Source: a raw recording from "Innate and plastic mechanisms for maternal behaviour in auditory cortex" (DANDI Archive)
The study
Mouse pups away from the nest emit ultrasonic distress calls, and virgin females can learn to retrieve them while co-housed with a mother and litter. The authors imaged calcium in excitatory or inhibitory auditory cortex neurons of female mice during pure tones, recorded pup calls, and calls morphed to be faster or slower, to ask how much call sensitivity is innate and how experience and oxytocin shape it.

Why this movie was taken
It is one of many raw recordings collected to compare neuronal responses across animals, experience and sounds; it was not chosen for what it shows. The C57BL/6 virgin female was co-housed while slowed calls were played, and imaged 24 h after first retrieving pups. Tempo-morphed calls (changed inter-syllable interval) were played; the session name suggests prototype call 71b. Sound times are not stored. In vivo two-photon imaging, one grey panel; excitatory neurons carry a calcium indicator (type not recorded), and cells brighten as calcium rises with firing. About 3.9 frames per s; 58.11 s excerpt (raw frames 548-781 of 1620). A 7-frame (1.8 s) running mean and 1.3 px smoothing blur fast events; residual flicker is photon noise. Fixed contrast; no motion or bleaching correction; scale and orientation unknown.

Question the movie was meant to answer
Which excitatory cells, if any, change brightness during the recording, when, and how are such changes distributed across cells and time?

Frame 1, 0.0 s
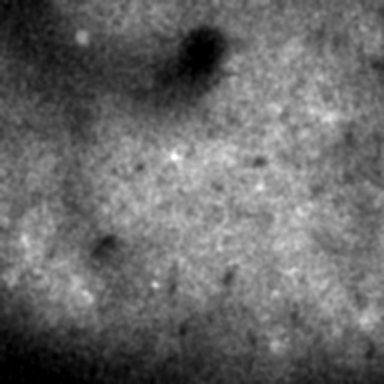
Excitatory neurons of the auditory cortex sit here in a dense felt of their own dendrites and axons, and their calcium indicator turns spiking into light. Action potentials open voltage-gated calcium channels, so a cell's brightness rises quickly during a burst and, with commonly used indicators, decays over about a second as calcium is pumped out. Most of the glow is neuropil, the summed signal of countless fine processes; few cell bodies stand out from it, as expected if resting neurons hold little calcium. The large dark patch and its trailing band are probably a surface vessel and its shadow, and the small dark spots are probably capillaries or unlabelled cells.

The experiment asks whether these neurons respond to pup calls replayed with altered syllable spacing, in a virgin that began retrieving pups a day earlier after hearing slowed calls. Cortical excitatory cells often fire sparsely, so only a few may answer, and not on every trial.

For now the network looks quiet or weakly active. A handful of compact bright spots stand out, but one frame cannot tell ongoing firing from high resting calcium, strong indicator expression or a brightly filled process. They form the baseline against which transients must be judged.

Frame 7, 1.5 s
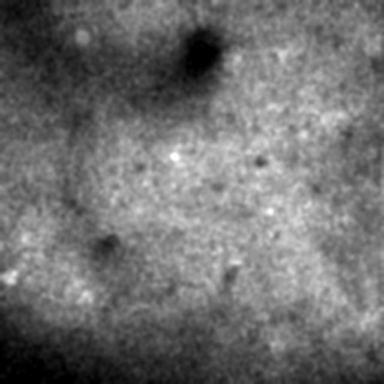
One neuron at the tissue edge, beside the bright lower-left neuropil patch, is probably starting to load with calcium. Its compact body is near background at 0.0 s and brightens steadily to 1.5 s, while the tissue around it keeps its structure. A small central compartment also brightens by 0.5-0.8 s and is strongest at 1.5 s. Calcium entry after a few spikes, into a cell body or a dendrite, would produce both. Over the same interval a spot below the right dark hole and one near the lower capillary-like streaks fade, which could be clearance from an earlier load.

The neuropil is not silent: its glow rises by several per cent across the field, as weak shared activity in many axons and dendrites would make it do, though a small change of plane could too. The small dark holes also seem to change outline, but no more than photon noise would make them, so they do not by themselves show movement. The brightest central spot persists, probably reflecting strong expression or high resting calcium.

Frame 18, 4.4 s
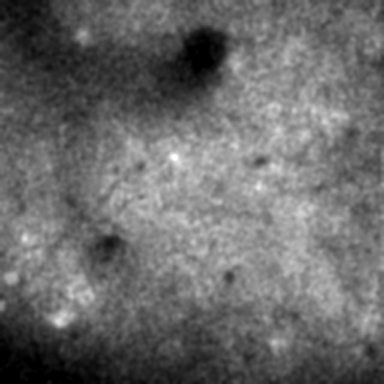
Two neighbouring cell bodies in the lower-left tissue show calcium transients, one after the other. The round body at the tissue edge, already rising at 1.5 s, is brightest at about 2.0-3.3 s, then dims by 4.4 s while keeping its place and outline, as expected if a burst loaded it with calcium that is now being cleared. This makes its earlier brightening much more likely to be spiking. A second body, nearer the dark margin, emerges at about 2.6-3.1 s, is brightest near 4 s and is still bright at 4.4 s; a patch between them brightens more modestly.

The two peaks are about a second and a half apart, which argues against one brief shared input, though the running mean blurs onsets. The central spot from the last note is gone by 2.3 s; its abrupt rise and fast fall suit a brief calcium event in a small compartment. The wider neuropil rises too, by roughly a tenth at 2-3 s, and is back to its starting level by 4.4 s, so a weak shared wave accompanies the two cells. The image structure differs slightly from later seconds, so a small change of plane cannot be ruled out. A link to a call is unknown.

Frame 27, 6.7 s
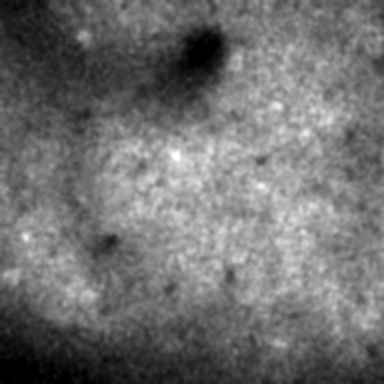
The second lower-left neuron, beside the dark margin, loses its signal: it dims from 4.6 s, is faint by 5.1-5.6 s and then merges with the neuropil. Allowing for the running mean, its calcium stayed up for about a second and then fell, which fits a short run of spikes followed by pumping and buffering. Its round neighbour at the tissue edge also keeps dimming, and the patch between them dims less. None of the three fires strongly again.

The fading outline of the round body is what clearance itself would produce. The nearby dark holes vary no more than noise predicts, so movement is possible but not shown.

Between about 5 and 6.7 s the central and right neuropil brightens by nearly a tenth, a second slow rise after the one near 2 s. Weak, shared activity in many axons and dendrites could do this, but a slightly different plane or a blood-volume change could too. No new cell body clearly joins in, so this is not yet evidence of population recruitment.

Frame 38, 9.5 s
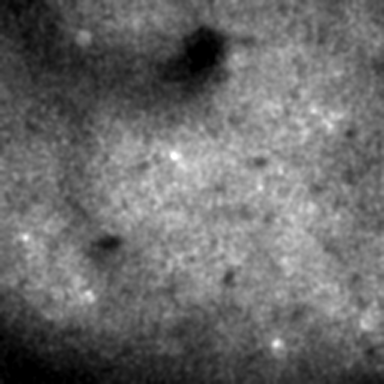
The modest neuropil brightening peaks near 7.2 s and then reverses: the felt of axons and dendrites dims across the central and right tissue, and by 9.5 s it is as low as before the rise. Calcium clearing after weak shared activity could do this. The image structure stays as constant over these seconds as it does elsewhere in the recording so far, which gives no positive sign of a depth shift, but a small change in blood volume or plane could still contribute.

Against this falling background, one compact spot near the lower tissue margin brightens by 8.2 s, peaks near 9 s and is still bright at 9.5 s, making it the best new candidate for local calcium entry. A branched process in the upper-right neuropil becomes distinct at about 7.7-8.2 s; it is probably a dendrite or axon loaded with calcium. The round lower-left neuron recovers slightly near 7.2 s, in step with the neuropil, then fades into its surroundings; it gives no second burst.

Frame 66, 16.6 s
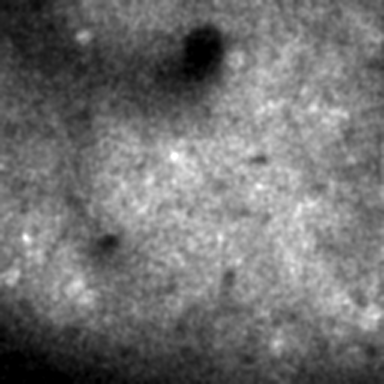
The round excitatory neuron at the far left edge of the tissue, the one that was bright at 2-3 s, now fires again and more strongly. Its compact cell body is lost in the neuropil at 10.8 s, far outshines everything by 11.8 s, remains so at 13.1 s, has lost much of its signal by 14.3 s and is a faint trace at 15.4-16.6 s. It keeps the same place and outline in both episodes, and the surrounding tissue changes little, so refocusing cannot easily explain it. A burst or closely spaced bursts probably opened voltage-gated calcium channels, with pumping and buffering then clearing the load over a second or two. Display saturation and the running mean hide the peak and exact onset.

No neighbour follows with comparable strength, indicating sparse, cell-specific recruitment. The second burst comes about ten seconds after the first; whether a call drove either is unknown.

The lower-margin spot dims through 13.1 s, consistent with calcium clearance. By 16.6 s the right neuropil and a lower-left patch brighten modestly, in another of the slow shared rises that recur across the neuropil.

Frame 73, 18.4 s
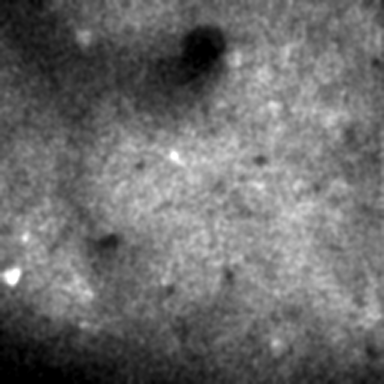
The same far-left excitatory neuron fires a third time, about 5 s after its last burst. Its cell body is a faint trace at 16.4 s, climbs by 16.9 s, saturates the display by about 17.2 s and stays near that level to 18.4 s, so clearance has barely begun. The steep rise in one compact body, with its bright neighbour just above almost unchanged, strongly favours a fresh burst and renewed calcium entry over refocusing.

This time it is not alone. A compact body in the upper-right tissue, close to the large vessel, brightens sharply from 16.6 s, is at its peak from 17.2 to 18.2 s and begins to fall at 18.4 s. Allowing for the running mean, its calcium jumped within a frame and decayed with a time constant of roughly half a second, the course of a brief burst. A small body at the lower-left dark margin also rises by 17.2 s and peaks near 18.2 s. These three rises within about a second could reflect a shared input, possibly a sound, but spontaneous coincidence is possible.

The central and right neuropil meanwhile dims, so only a few cells take part.

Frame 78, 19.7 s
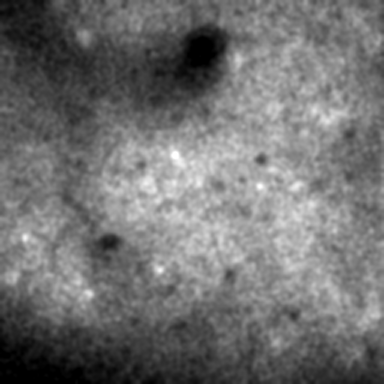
The far-left neuron now clears its third calcium load without firing again. Its cell body is still saturated at 18.4 s, drops steeply by 18.9 s and is a faint patch by 19.7 s, while its bright neighbour just above holds steady, so lost focus is an unlikely cause. The upper-right body beside the vessel and the small one at the lower-left dark margin fade over the same second, so all three clear together. Pumps and buffers probably removed the calcium once spiking stopped. These plateaus are close to the averaging window, so each burst was probably briefer than it looks.

A compact spot to the right of the lower-left dark hole emerges at about 19.5 s and is much brighter at 19.7 s; it is probably a small soma or dendrite beginning a transient, since its rise is steep and its surroundings keep their structure. A body in the left-central neuropil also brightens at 19.5-19.7 s. The central neuropil rises with them from about 19.0 s, so this looks like another weak shared wave in which one or two cells take part more strongly.

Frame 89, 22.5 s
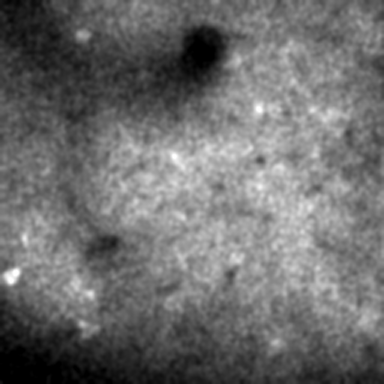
The far-left excitatory neuron fires a fourth time. Its cell body stays faint through about 21.0 s, is bright by 21.5-21.8 s and remains near display saturation at 22.0-22.5 s, implying fresh calcium entry from another burst. Its displayed rises now stand at about 1.5, 11.5, 17 and 21.5 s. The last gaps are roughly 5 s and the first about 10 s, which could reflect repeated sounds with one failure or irregular bursting; without sound times these cannot be separated.

The compact spot right of the lower-left dark hole is bright until 21.0 s and merges with the neuropil by about 22.0 s. Allowing for averaging, it rose abruptly and decayed with a time constant near half a second, so a brief calcium transient explains it better than a process crossing focus. The left-central body also dims by 21.5 s.

A body in the upper-right neuropil, below the one active near 17-18 s, rises steeply at 21.5-22.0 s with similar kinetics, and the small body at the lower-left dark margin brightens again. Two other cells thus join the far-left neuron within about a second. The neuropil peaks near 20.7 s and then dims, so recruitment stays confined to a few cells.

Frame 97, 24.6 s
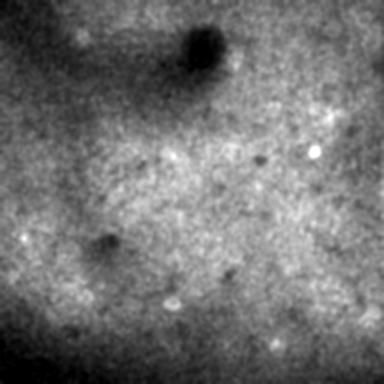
Another excitatory neuron now fires strongly: a compact, round cell body in the right neuropil, drifting up from about 22 s, is brighter by 23.8 s and saturates the display by 24.1-24.6 s. Nearby holes and processes change far less, so a burst with rapid calcium entry is more likely than refocusing.

The far-left cell is meanwhile clearing its fourth load, falling from about 23.0 s to a weak patch by 23.8-24.1 s. The upper-right body that rose with it fades by 23.6 s, and the small one at the lower-left dark margin peaks near 22.8 s and is gone by about 24.1 s. Their shared fall is clearance after near-coincident bursts. The right cell rises about 2 s after their onsets, so it belongs to a later event; it could prefer a different part of a sound or burst independently.

A small ring-shaped profile emerges in the lower tissue from 24.1 s and is still brightening at 24.6 s, probably a soma with a dimmer nucleus loading with calcium alongside the right cell. Recruitment stays sparse, but it comes in small groups rather than strictly one cell at a time.

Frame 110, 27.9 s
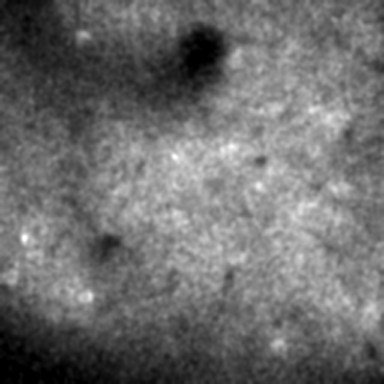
The right-hand excitatory neuron is clearing its calcium after one strong transient. Its cell body stays saturated to about 26.4 s, falls through 26.9-27.4 s and almost merges with the neuropil by 27.9 s, with no second burst. It spends about three seconds above half-height, longer than the averaging window, so its calcium stayed raised through a longer or repeated burst, though display saturation hides the true peak.

Other cells are active in the same seconds. The ring-shaped lower profile peaks near 25.1 s and declines gradually to background by about 27.6 s, as calcium clearance from a soma should look. An elongated upper-central body climbs from about 25 s, almost reaches display saturation near 26 s and is still fading at 27.9 s. The lower-margin spot peaks around 25-26 s. These overlapping rises, spread over about two seconds, could be a small group answering one input at different delays, or coincidence. A compact lower-left body brightens weakly from about 26.9 s.

The far-left neuron shows no burst near 26-27 s, so its bursts do not keep a strict 5 s rhythm. The neuropil peaks near 25.3 s and then dims, so strong activity remains confined to a few cells.

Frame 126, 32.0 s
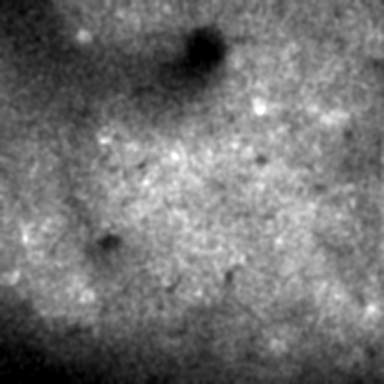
After about three quieter seconds, the upper-right neuron that was bright near 22 s fires again. Its compact body, indistinct from its surroundings at 30.7 s, appears by 31.2 s and reaches display saturation by 31.7-32.0 s, with no decay yet. It occupies the same site as before, and the tissue structure around it does not change, so fresh calcium entry explains the rise and recurrence makes refocusing unlikely.

Two other bodies brighten with it: one at the lower-right tissue edge, rising from 31.2 s, and one at the upper-left border of the central neuropil, rising steeply from about 31.7 s and already bright at 32.0 s. Three cells starting within about half a second suggest a shared input, possibly a sound, although spontaneous coincidence cannot be excluded. The neuropil rises too from about 31 s, but only modestly.

The far-left neuron shows no strong new burst, further weakening a 5 s rhythm. The compact lower-left body dims by 29-30 s and recovers only partly, while the upper-central body continues its slow fade through 30 s. Strong activity has moved to different cells without broad recruitment.

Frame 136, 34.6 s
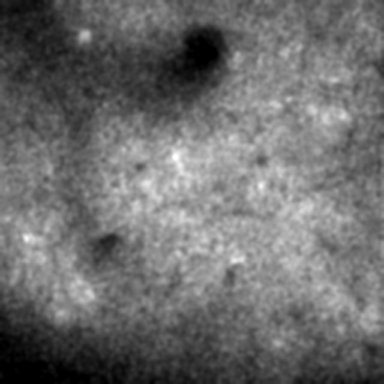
The small burst of activity now includes a left-central excitatory neuron. Its compact body is a small bright spot at 32.0 s, rises sharply by 32.5 s, is close to display saturation from about 32.8 to 33.8 s, then falls from 34.0 s and is much weaker by 34.6 s. It lies at almost the same place as the body that brightened more weakly near 20 s, so it may be the same cell. Its neighbouring dark hole and the persistent central spot change much less, so a brief burst and calcium clearance fit better than refocusing.

The upper-left border body is just as strong a participant: it peaks at 32.5-33.3 s, falls steeply at 33.5 s and is nearly gone by 34.3 s, with the fast rise and roughly half-second decay of a real transient. The lower-right edge body dims from 32.8 s, and the upper-right neuron is lost by 33.5 s. Four cells therefore overlapped, with onsets spread over about a second; a shared sound could have recruited them at different delays, or they fired independently. Most of these events last little longer than the averaging window, so durations are unreliable.

A small spot just above the lower dark streak emerges by about 34 s. The neuropil rises and falls only modestly.

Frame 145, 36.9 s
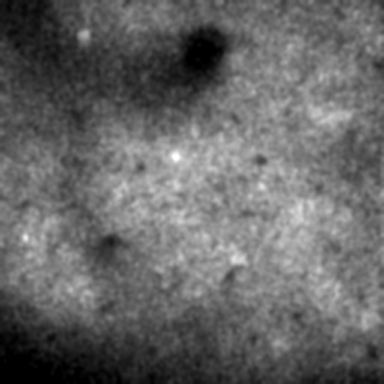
The excitatory network goes quiet again: no cell body produces a strong new transient between 34.6 and 36.9 s. The left-central neuron has cleared most of its load, and neither the far-left, right, upper-right nor upper-left border neuron fires again, so no active cell has drawn its neighbours into sustained firing.

The changes that do occur are slow and shared. The lower-left patch fades from about 35.3 s, and the central neuropil dims by roughly a tenth towards 36.9 s. Calcium clearing from weakly active processes could do this; a change in blood volume or plane could too, but the image structure stays as similar as it was earlier, so movement is not demonstrated.

A compact spot just above the lower dark streak is brightest near 35.8 s and weakens by 36.9 s, the best weak candidate for local calcium entry. A faint spot above the persistent central spot also comes and goes near 36.1 s, too weak to call firing. Strong events remain brief, separated by silent gaps; whether those gaps match silence between calls is unknown.

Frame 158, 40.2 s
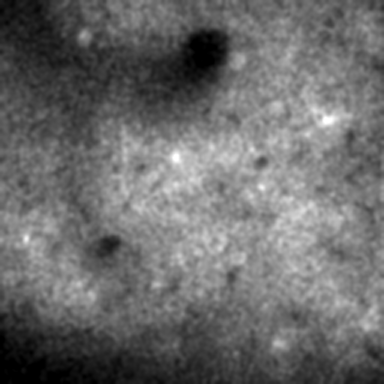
The branched process in the upper-right neuropil is the main change, and it is probably taking up calcium. It stays a dim, elongated band to 38.4 s, gains a compact bright junction by 39.2 s, and that junction climbs to near display saturation by 40.2 s with no decay yet. Spiking that opens calcium channels in a dendrite or small soma would produce this continuing rise, and the arms would look sharper simply because they brighten with it. The same process brightened near 8 s and more weakly at other times, so it is a recurrent candidate. Refocusing remains possible for so thin a structure, but the rest of the image keeps its structure and the dark holes vary no more than noise predicts, so nothing independent points to a depth shift.

The pale, round profile beside the large vessel, probably a resting soma, stays dim throughout, and the lower-margin spot becomes clearer from 39.7 s. The strongly active neurons seen earlier do not clearly fire again, so there is no broad recruitment.

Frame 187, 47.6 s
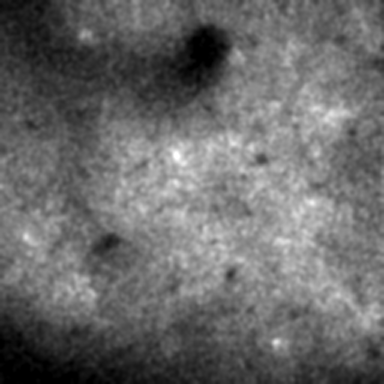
The excitatory network stays quiet for these seven seconds, with no cell body producing a transient like the earlier ones. The junction of the upper-right branched process is still bright at 41.5 s, dims by 42.8 s and has blended into a diffuse band by about 44 s, without recovering. Calcium clearance after weak spiking would produce this gradual fall of about two seconds, with the arms losing contrast as they empty; lost focus is possible but nothing else in the tissue indicates it.

The spot below the right dark hole is bright at 42.2-43.3 s and faint by 44.3 s. It has been visible on and off since the first frame, so it fits a persistently bright process or small soma with a fluctuating signal better than a single burst.

Small spots in the lower-left patch (44-45 s) and right neuropil (45.1 s, again at 47.6 s) brighten only modestly, as does the fluctuating lower-margin spot. They are weak candidates for spiking. The neuropil rises only slightly near 41 and 44 s, so any sounds played here recruited few visible cells.

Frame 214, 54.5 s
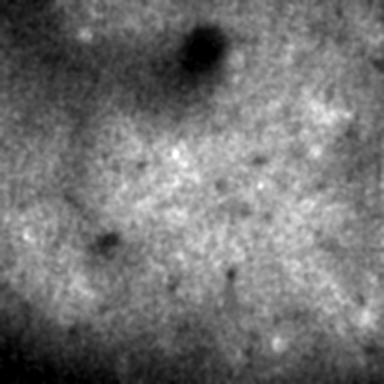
The lower-margin body gives the strongest activity for over ten seconds. It is already bright at 48.6-49.9 s, strengthens by 51.2 s, nears display saturation to 52.7 s, then falls from 53.2 s to its earlier level by 54.5 s. Renewed spiking and calcium clearance in a small soma explain this best: it is its third rise at the same site, after those near 9 and 25 s, and the tissue structure does not change with it.

The body at the upper-left border of the central neuropil, which fired near 33 s, brightens again at about 51-52 s, roughly half as strongly, and fades by 53 s. The two peaks nearly coincide, which could mean a shared input or chance.

The spot below the right dark hole fluctuates, brighter at 51-52 s and weaker near 53-54 s, which could be small calcium rises or slight changes of focus. The neuropil dims slightly, then rises from about 53 s. Over the same second and a half the right-hand neuron that fired at 24 s begins to brighten, while the lower-right tissue edge also brightens.

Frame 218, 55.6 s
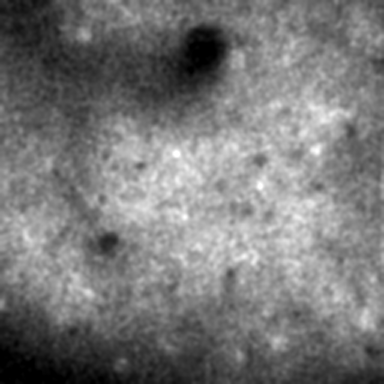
The neuropil brightens across the whole field in the largest shared rise so far: the felt of axons and dendrites climbs from 53 s to a peak at 55.6 s, about a fifth above its level then. A broad wave of weak activity could do this. However, the dark tissue margin brightens as well and the image structure begins to differ from that of the preceding seconds, which did not happen in the earlier, smaller rises. A movement of the brain, perhaps a slight change of plane, therefore probably contributes, and this cannot be read simply as population recruitment.

Against that background the right-hand neuron, which fired strongly at 24 s, keeps brightening and peaks at about 55.0-55.3 s. Its compact body stands well above its surroundings, so renewed calcium entry is likely, though weaker and slower than its first burst. The lower-margin body has largely cleared and stays dim.

A short curved profile just above the lower hole and a tiny spot in the central neuropil emerge over the same frames; they may be newly in focus. The spot below the right hole stays bright without a clear transient.

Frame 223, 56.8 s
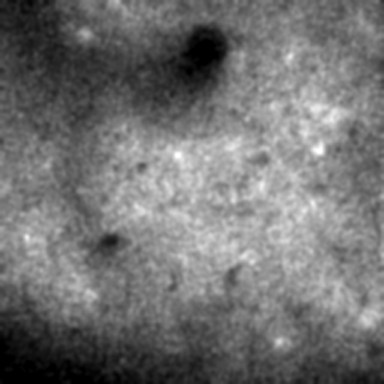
The large shared brightening subsides: the felt of axons and dendrites dims across the central tissue from about 56.1 s. This could be calcium clearing after weak activity, but the image structure has also drifted further from that of the earlier minutes and the tissue begins to slide sideways, so movement now certainly competes with activity as an explanation.

The right-hand neuron stays bright while its surroundings dim, holding about the same contrast since 55 s. Refilling by continued spiking would keep it there, without the steep rise of its first burst. The curved profile above the lower hole brightens to a small ring by about 56.3 s and then fades by 56.8 s; its course resembles a brief transient in a soma with a dim nucleus, but it comes while the tissue is moving, so refocusing is as likely.

The tiny central spot is lost by 56.3 s, and the spot below the right hole fades somewhat by 56.8 s. The lower-margin spot tightens and a small upper-right spot appears by 56.8 s; either could be refocusing. No shared recruitment of cell bodies is visible.

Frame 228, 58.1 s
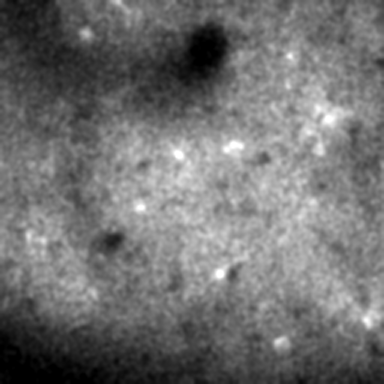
Several profiles brighten as the recording ends, but the brain is moving at the same moment, so firing and refocusing cannot be cleanly separated. A compact body beside the dark lower streak is indistinct at 56.8 s, appears by 57.3-57.6 s and nears display saturation by 58.1 s. An elongated profile in the upper-central neuropil rises from about 57.3 s, and a left-central spot strengthens from about 57.1 s. The upper-central profile is at the site that brightened strongly near 26 s, so a second calcium transient there is plausible; the other two are new.

Over the same second the tissue slides sideways abruptly and the image structure departs furthest from the rest of the recording even after that slide is allowed for. Bright bodies also appear in the upper tissue, at the left and lower-right edges, and at the branched upper-right process. So many new features at once suggest that a slightly different plane has come into view. A shared input, possibly a sound, or a startle that both moved the animal and drove cells could also do this.

The right-hand neuron fades, through clearance or lost focus. No decay is seen before the excerpt ends, so the usual test of a transient is missing.

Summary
Excitatory neurons report spiking through calcium: bursts open calcium channels, the indicator brightens, then pumps and buffers clear the load. One far-left neuron fired four times, near 1.3-3.6, 11.5-14.3, 16.9-18.9 and 21.5-23.6 s. Others joined in small groups. A second lower-left cell followed at 3-5 s. A body by the large vessel and one at the lower-left margin rose at 17-18 s. A spot beside the lower-left hole fired at 20-21 s, an upper-right neuron at 22 s, and right-hand, ring-shaped and upper-central cells at 24-28 s. The upper-right, lower-right edge, upper-left border and left-central cells overlapped at 31-34 s. Activity was then weak until a lower-margin body fired at 50-53 s, with weaker repeats from the upper-left border (51-52 s) and right-hand (54-57 s) cells. The neuropil rose and fell in slow shared waves of about a tenth, and by about a fifth at 53-56 s. From about 55 s the tissue moved, so the profiles that brightened at 57-58 s are uncertain.

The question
The movie answers the question partly. About a dozen sites, most of them probable cell bodies, changed brightness convincingly, and several did so more than once: far-left (four times), upper-right (22 and 32 s), lower-left margin (18 and 23 s), right-hand, upper-left border and lower-margin. Several of the brief events, once averaging is allowed for, rise almost at once and decay with a time constant near half a second, as calcium should. Activity was sparse, scattered and concentrated before 34 s, often in groups of two to four cells within about a second. Sounds likewise drive only a small fraction of auditory cortex neurons strongly at any instant in awake rats [PMC2214813]. Dark holes appeared to change shape, but no more than photon noise predicts. Tissue structure was steady from about 5 to 54 s, so movement is a serious rival mainly at the end and perhaps in the first seconds. Without sound times, the movie cannot show whether calls drove any event. Averaging and saturation hide true onsets, durations and peaks.

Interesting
1. The far-left neuron's four bursts were separated by about 10, 5 and 5 s, then stopped. Repeated sounds followed by adaptation could do this, but so could spontaneous bursting; onset times across cells show no reliable 5 s rhythm. The bursts are nearly certain, the rhythm is not. Aligning the full recording to sound times, with silent trials, would test it.

2. Cells fired in shifting small groups: the lower-left margin body rose with two far-left bursts, and four other cells overlapped near 32 s. A shared sound recruiting different cells on different presentations is plausible, with moderate confidence in the grouping and low confidence in the cause. Comparing groups across repeats of one call would test this.

3. In another recording of the same field, also during tempo-morphed calls, the far-left, right-hand, upper-central, lower-margin and branched upper-right sites brightened strongly again. Repeated activity at these sites makes chance noise unlikely and marks them as favoured by this situation or simply as active cells. The upper-right, left-central and upper-left border cells did not clearly recur there. The late cluster at 57-58 s coincided with a sideways slide of the tissue; axial shifts of several microns alter brightness in awake mice [PMC7318612], so a second structural label and volumetric imaging would be needed to separate calcium entry from refocusing.

